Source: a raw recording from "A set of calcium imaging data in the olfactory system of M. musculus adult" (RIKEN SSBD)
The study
In vivo two-photon GCaMP imaging of the adult mouse olfactory system (sensory neurons, their axon terminals in glomeruli, and mitral/tufted cells), comparing activity during nasal airflow and during odors at several dilutions.

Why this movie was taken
It is one trial of a concentration series that also has a blank, other acetophenone dilutions and guaiacol. The mouse is tracheotomized, with artificial sniffing of one cycle per 0.6 s (inferred). GCaMP3 reports calcium in mitral/tufted cells, inferred to be dendrites in glomeruli. Odor: acetophenone 1:300 (read from the file label). Stimulus times are not recorded; onset near 55 s is inferred. Both panels show the same 453 x 24 µm strip, 0.66 µm per pixel. Top: fluorescence, fixed contrast, lightly smoothed. Bottom: dF/F against the mean of 48-53 s, 4 µm blur: black no change, red +30%, yellow +80%, white +150% or more, blue -25%, cyan -50%. 214 frames, 0.103 s apart, each the mean of 3 scans, cover 48.0-69.9 s of a 73 s recording. No motion or bleaching correction, so tissue shifts can mimic signal changes; detector offset is not subtracted.

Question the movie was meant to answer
Does mitral/tufted calcium signal change during this odor trial and, if so, where along the strip, when and in which direction?

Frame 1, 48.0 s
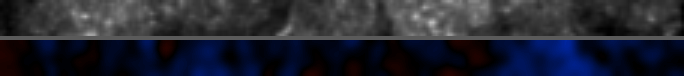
The strip probably crosses several glomeruli of the olfactory bulb, where sensory axons excite the dendritic tufts of mitral and tufted cells. In the mouse, each glomerulus collects axons from sensory neurons that share one odorant receptor, so acetophenone should drive some glomeruli more than others. Periglomerular and short-axon cells add inhibition, so a glomerulus can also be suppressed. GCaMP3 brightens as calcium enters the dendrites during synaptic input and spiking, following activity over hundreds of milliseconds. Because sensory neurons can also respond to airflow itself, the artificial sniff may drive rhythmic activity before any odor arrives. The trial asks which glomeruli acetophenone moves away from that state, and in which direction.

The dendrites are now in their pre-odor state. Bright, grainy neuropil patches separated by darker gaps fit tufts packed into neighboring glomeruli, with brightness reflecting indicator level as well as calcium. Most of the strip stays near its baseline average, with small scattered deviations that are probably noise. One broad stretch, in the dimmer neuropil beside the brightest patch, sits roughly a tenth below its own mean. It may be in a trough of ongoing or sniff-locked activity, though tissue movement could also produce this, and one frame cannot decide.

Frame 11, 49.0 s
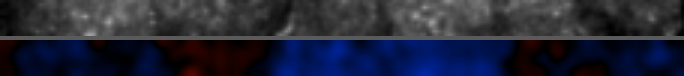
The mitral/tufted dendrites are not resting at a flat baseline. Before any expected odor, each patch swings up and down at close to the pace of the artificial sniff. The brightest neuropil patch peaks about 14% above its mean at 48.1 s, falls to about -13% by 48.5 s, peaks again at 48.7 s and is low at 49.0-49.1 s. The neighboring patch follows nearly in step, with a first dip at 48.4-48.5 s. The dimmer neuropil on the far side of that neighbor runs roughly opposite, raised near 48.4 s, low at 48.7 s and raised again now. Because the changes stop at patch borders, they fit separate glomeruli driven by airflow at different sniff phases.

Peaks and dips about 0.6 s apart match the sniff cycle, though two cycles are too few to prove locking. The falls, about 20-27 percentage points over 0.3-0.4 s, are small and gradual enough for a calcium indicator riding on rhythmic activity, and the grains hold their places, though slight axial movement could contribute. The low stretch at 48.0 s was likewise transient. An odor response will have to outlast or exceed these swings.

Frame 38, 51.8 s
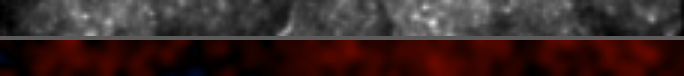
The mitral/tufted dendrites keep cycling around their pre-odor level, now clearly at the pace of the artificial sniff. The brightest neuropil patch peaks near 49.3, 49.9, 50.6, 51.2 and 51.7 s, about 0.6 s apart, and swings by roughly 12% either side of its mean. Its neighbor and the far bright patch rise nearly with it, in smaller swings of about 5-7%. The dimmer neuropil between those two peaks about 0.24 s later, close to half a cycle, and the patches beyond the brightest one lag by about 0.1 s. Each glomerulus therefore seems to keep its own sniff phase. Some odorant receptors also sense mechanical stimuli, which is thought to support sniff-coupled timing (PMC7198493), so airflow acting on sensory neurons is the likely drive; local inhibition may sharpen the contrast. Steady in-plane position and phase steps at patch borders argue against movement as the main cause.

At 51.8 s most patches are raised together, by less than about 10%, because early patches are still high as late ones rise; the opposition has not faded. No patch has yet made a sustained departure from baseline.

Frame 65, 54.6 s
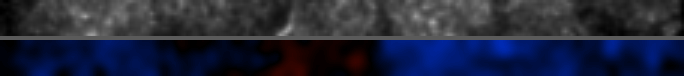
The mitral/tufted dendrites go on cycling with the artificial sniff, and each glomerulus keeps its phase. The brightest neuropil patch dips near 52.1, 52.7, 53.3, 53.9 and 54.5 s, one sniff apart, each time to about -13%, and recovers to about +10% between. The dimmer neuropil beyond the neighbor still rises when these two are low, as at 53.8 and 54.4 s. At 54.2 s the patch on the brightest patch's other side is slightly low while the brightest is high, with a sharp change at the border, because it follows about 0.1 s or more behind. Sharp phase borders fit separately driven glomeruli better than one uniform brightness change, although uneven axial movement remains possible.

The neighbor's peaks grow from about +5% early in the movie to +11-14%, perhaps because its airflow drive strengthens or its inhibition weakens slightly. The patch beyond the brightest one has one larger rise, to about +14%, at 52.4-52.5 s, then returns to its usual range.

The dip at 54.6 s spans several patches but spares the neighbor, which is already past its trough. Because it matches the earlier dips in depth and timing, it is not evidence of odor-evoked inhibition; that would have to persist.

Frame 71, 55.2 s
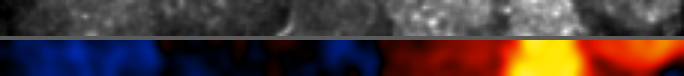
The mitral/tufted dendrites of one glomerulus now respond strongly, probably to the first inhalation carrying acetophenone. The patch just beyond the brightest one, away from its usual neighbor, stays slightly below baseline until 55.0 s and is barely raised at 55.1 s. By 55.2 s it is up roughly 80%, far beyond any earlier swing. The signal fills the patch and stops near its borders while surrounding grains hold their places, so calcium entry explains it better than movement. Such a steep rise suggests near-synchronous receptor-axon input to the whole tuft.

The next patch outward finishes an ordinary sniff-sized swing near 54.9 s, then climbs from 55.1 s to about 45%, more at its center, along a curved border, probably a second activated glomerulus. The brightest patch recovered from its dip by 54.7 s, so that was not lasting inhibition. Its present rise of about 14% is within its pre-odor range, but it comes only 0.4 s after the last peak instead of 0.6 s, so the odor may already have advanced or briefly added to its drive. The far bright patch is about a tenth low, which is close to its usual sniff trough, so no inhibition can be inferred yet.

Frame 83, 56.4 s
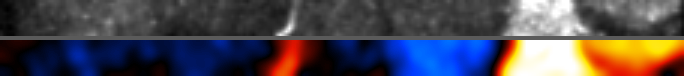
The odor now drives opposite calcium changes in adjacent glomeruli and quiets the airflow rhythm elsewhere. The strongly activated tuft reaches about +150% by 55.4 s and stays there for about a second, hidden above the display ceiling. The glomerulus beyond it stays excited but rises and falls between roughly 45 and 80%, with peaks near 55.4, 55.9 and 56.5 s. That rhythm fits renewed drive with each sniff.

The formerly brightest patch loses its small rise by 55.4 s, falls below baseline by 55.5-55.6 s and reaches about -27 to -30% by 56.2-56.4 s. Its bright grains fade while its borders hold, its rhythm nearly vanishes, and the drop outlasts a sniff. In the blank trial the same glomerulus instead rises at about this time, so this suppression needs odor. Short-axon cells that inhibit other glomeruli could cause it, but in similar recordings suppressed mitral/tufted calcium usually came with less glutamate input (PMC8059884), so silenced sensory axons are at least as likely.

The dim neuropil loses its rhythm too, while the neighbor and the far patch keep only a weak one; the far patch sinks to about -12% before easing. A thin process at the neighbor's edge brightens by about 35-40% from 55.8 s, one sniff after onset, probably a dendrite of an odor-excited cell.

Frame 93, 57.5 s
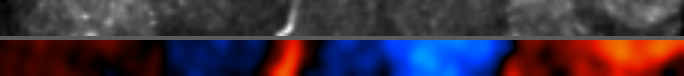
The strongly activated glomerulus loses its response while the excited glomerulus beyond it and the thin process keep theirs. Its tuft falls from its plateau at about 56.5 s to about +80-100% by 56.7 s, roughly +35% by 57.2 s and near +10% by 57.5 s. This smooth decline, with a time constant of about 0.5 s, fits GCaMP3 and calcium decay once drive has nearly stopped. The glomerulus beyond it peaks again near 57.1 s, about a sniff after its 56.5 s maximum, yet the falling tuft shows no matching rebound. Odor is therefore probably still arriving, and this tuft may be silenced by depolarization block in its sensory neurons or by feedback inhibition. An odor offset with slower decay elsewhere is not excluded.

The suppressed glomerulus stays near -30%, so its inhibition does not need that tuft's continued high activity; other glomeruli or reduced sensory input could maintain it. The thin process remains elevated by about 30-50% and pulses with each sniff. The far patch recovers from its dip and its sniff rhythm returns, peaking at about +12% near 57.2 s, while the dim neuropil beside it stays slightly low without a clear rhythm.

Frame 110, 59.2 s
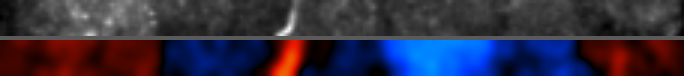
The odor response is now shrinking but still paced by sniffing in the outermost glomerulus. Its dendrites peak near 57.7, 58.2 and 58.9 s, one sniff cycle apart, and the peaks fall from about +65% to about +37%. The troughs deepen from about +30% to +10% by 59.2 s, so calcium is clearing further between inhalations. Receptor adaptation, feedback inhibition or falling odor concentration could each weaken the drive. These peaks now lead the neighbor glomerulus's small rhythm by about 0.1 s, whereas before odor they trailed it by about 0.1 s, so odor has moved this glomerulus earlier in the sniff.

The tuft that responded most strongly does not simply return to baseline: it crosses below it by 57.9-58.1 s and reaches about -11%, with almost no rhythm. Indicator decay alone would stop at baseline, so this tuft has probably lost its ongoing airflow-driven activity to inhibition or to silenced sensory input. The suppressed glomerulus beside it holds a little below -30%, also almost without rhythm, while the thin process pulses between about 30 and 50% up.

The far bright patch now pulses between about +5 and +18%, around a raised mean near +10%, so weak excitation or disinhibition probably adds to its sniff rhythm.

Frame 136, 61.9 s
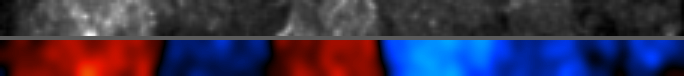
The odor-excited cells shut down as two other glomeruli jump up, probably because acetophenone is leaving the nose. The outermost glomerulus's dendrites still pulse each sniff, but peaks fall from about +28% at 59.4 s to +17% at 60.65 s; they reach baseline by 61.0 s and roughly -15 to -18% by 61.9 s. The thin process pulses between about 30 and 50% until 61.4 s, then drops to about +10%. This nearly joint loss, some 6 s after onset, fits odor offset and makes offset unlikely for the strongest tuft's earlier collapse.

The far bright patch pulses between about +3 and +17% until 61.1 s, then jumps to about +36% at 61.5 s, as the suppressed glomerulus's usual neighbor reaches about +25%; both then pulse around a higher mean. The neighbor's rhythm had been recovering gradually since about 57 s. Fixed grains and sharp borders favor calcium entry, probably from release of inhibition, rebound firing or an off response. In the blank trial the far patch also rises briefly near 61.5 s, so switching of the airflow may contribute there, but the neighbor hardly changes.

The suppressed glomerulus sinks slightly further, to about -35%, so its inhibition outlasts the excitation.

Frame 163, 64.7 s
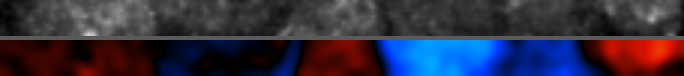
The odor-excited outermost glomerulus becomes rhythmic again, but at a changed sniff phase, while the neighbor keeps its late rise. The outermost dendrites peak near 62.3, 62.9, 63.4, 64.0 and 64.7 s, every 0.6 s, with peaks growing from about +4% to +28% and troughs near or below baseline. Airflow drive is therefore probably returning, although leftover odor could add to it. Before odor this glomerulus trailed the neighbor by about 0.1 s; it now trails by about 0.23 s, so the two alternate more than they did. Lasting adaptation of the sensory neurons or altered inhibition could delay it.

The neighbor swings between about +5-15% and +32-35% with each sniff, around a mean near +19%, well above its pre-odor swings. It is low at 64.7 s only because that is a trough. The far bright patch also pulses, with peaks declining from about +27% to +20%. The dim neuropil beyond the neighbor regains a small rhythm from about 63.3 s, rising toward baseline.

The suppressed glomerulus stays near -36%, and the once-strongest tuft near -17%, both without visible rhythm. Their ongoing input is probably still reduced by lasting inhibition or sensory adaptation, though bleaching may add a little.

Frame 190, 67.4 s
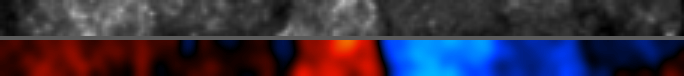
The glomeruli that are still rhythmic continue to follow each sniff, while two remain suppressed and silent. The outermost dendrites peak near 65.3, 65.8, 66.4 and 67.0 s, about 0.6 s apart, at about +30%, +21%, +22% and +14%, and dip to or just below baseline between. Their drive is therefore fading again after its partial recovery. The suppressed glomerulus's usual neighbor alternates with them, swinging between about +5% and +28% around a mean near +17%, and the far bright patch follows in step with the neighbor at roughly half to two-thirds the size.

This alternation differs from the pre-odor pattern, when the outermost glomerulus rose nearly with the neighbor and only the dim neuropil opposed it. The odor has left the outermost glomerulus about 0.15 s later in the cycle. Its return is sniff-paced rather than one slow renewed response, so airflow drive explains it better than fresh odor.

The dim neuropil beyond the neighbor regains its rhythm, with peaks reaching about +9% by 67.0 s. The suppressed glomerulus stays near -36% and the once-strongest tuft near -17%, with no clear rhythm, some 12 s after onset. Their airflow drive is probably still blocked, by lasting inhibition or adapted sensory neurons.

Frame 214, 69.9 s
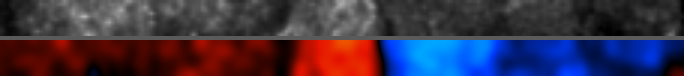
The neighbor glomerulus and the far bright patch keep pulsing with airflow, while the odor-altered glomeruli do not regain their earlier state by the end of the movie. The neighbor peaks near 67.4, 68.05, 68.6, 69.25 and 69.85 s, one sniff apart, and its peaks grow from about +26% to +36%. Its troughs also rise, from about +3% to +14%, so it has a lasting gain beneath the rhythm, perhaps from disinhibition. The dim neuropil beyond it now pulses strongly, with peaks near +12% to +17%, following the neighbor by about 0.17 s. That is less than the near-half-cycle lag before odor, so its timing as well as its strength has shifted.

The outermost glomerulus peaks at only about +8% at 67.6 s and barely reaches baseline at 68.25 s, then sinks to about -16% while its pulses shrink, so its drive is weakening. The suppressed glomerulus remains near -36% and the once-strongest tuft near -17%, nearly 15 s after onset, both without rhythm. The blank trial ends only about 2-8% below baseline in these patches with the rhythm intact, so drift or bleaching can explain only part of the decline. Inhibition or lost sensory drive is more likely.

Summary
Mitral and tufted cell dendrites receive sensory-axon input in glomeruli, while local interneurons can suppress them. GCaMP3 reports the resulting calcium. From 48 to 55 s, every patch pulsed with the 0.6 s sniff, by about 5-12%, each at its own phase, which fits airflow drive. At 55.2 s one glomerulus rose about 80%, reaching +150% by 55.4 s, and the outermost one beyond it reached 45-80% with sniff-paced peaks. The adjacent, formerly brightest glomerulus fell below baseline by 55.6 s and to about -27% by 56.4 s, and the rhythm weakened or vanished in patches farther along. The strongest response collapsed by 57.5 s and went below baseline by 58.1 s. The outermost response faded by 61.0 s, and a thin process that had stayed bright followed from 61.4 s. Around 61.5 s the suppressed glomerulus's other neighbor and the far bright patch jumped up and kept pulsing. At 69.9 s the suppressed glomerulus was near -36% and the strongest responder near -17%, both without rhythm, so recovery was incomplete.

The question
Yes: calcium changes during this trial, in both directions and by glomerulus. Two adjacent glomeruli toward one end of the strip are excited from 55.2 s, one briefly (about 2 s) and one for about 6 s. The next glomerulus inward is suppressed from 55.6 s to the end. Its inward neighbor rises after 61.3 s; the far bright patch dips slightly at onset, then rises from about 57 s and further near 61.5 s. Frames at 55.2, 56.4, 57.5, 61.9 and 69.9 s show this. The blank trial keeps its rhythm throughout and ends within about 8% of baseline, so drift and bleaching cannot explain most of the decline. The blank is not silent: its brightest glomerulus rises by up to about 50% near 56 s, and brief changes occur near 61.5 s, so switching the airflow or trace odor has effects of its own. The answer is clear for location, direction and timing, but only partial for cause, because stimulus times are unrecorded and input was not imaged.

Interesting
1. The strongest glomerulus stops responding while its neighbor is still driven, then falls below baseline. It does so at 1:100 too; at 1:8100 the fall is slower and stepped by the sniff. Its sensory neurons may enter depolarization block, a silencing seen after burst firing in sensory neurons lacking olfactory marker protein (PMC7198493), or feedback inhibition may silence it. I am fairly sure the collapse is real, less sure of the cause. Test: image axon terminals and dendrites together across dilutions; block would shorten terminal responses too.

2. Suppression outlasts excitation by many seconds and abolishes the sniff rhythm. Lateral inhibition or lost sensory drive could maintain it; work imaging glutamate and calcium together favors reduced input (PMC8059884). I am fairly sure of the suppression, less of its full duration. Test: record longer, image glutamate release onto these dendrites, or block GABA receptors locally.

3. Odor shifts sniff timing. Relative to the neighbor, the outermost glomerulus lags about 0.1 s before odor, leads by about 0.1 s during it and lags about 0.23 s afterward; in the blank its lag stays near 0.08 s. Changed latency of sensory input is a likely cause. Test: record the sniff signal and image the axon terminals.

4. The thin process brightens about 30-50% from 55.8 to 61.4 s, pulsing with each sniff, while neuropil beside it is slightly low. It may be a dendrite of a cell belonging to another, odor-excited glomerulus, a guess from similar timing. Test: trace it in a volume stack or by single-cell dye filling.

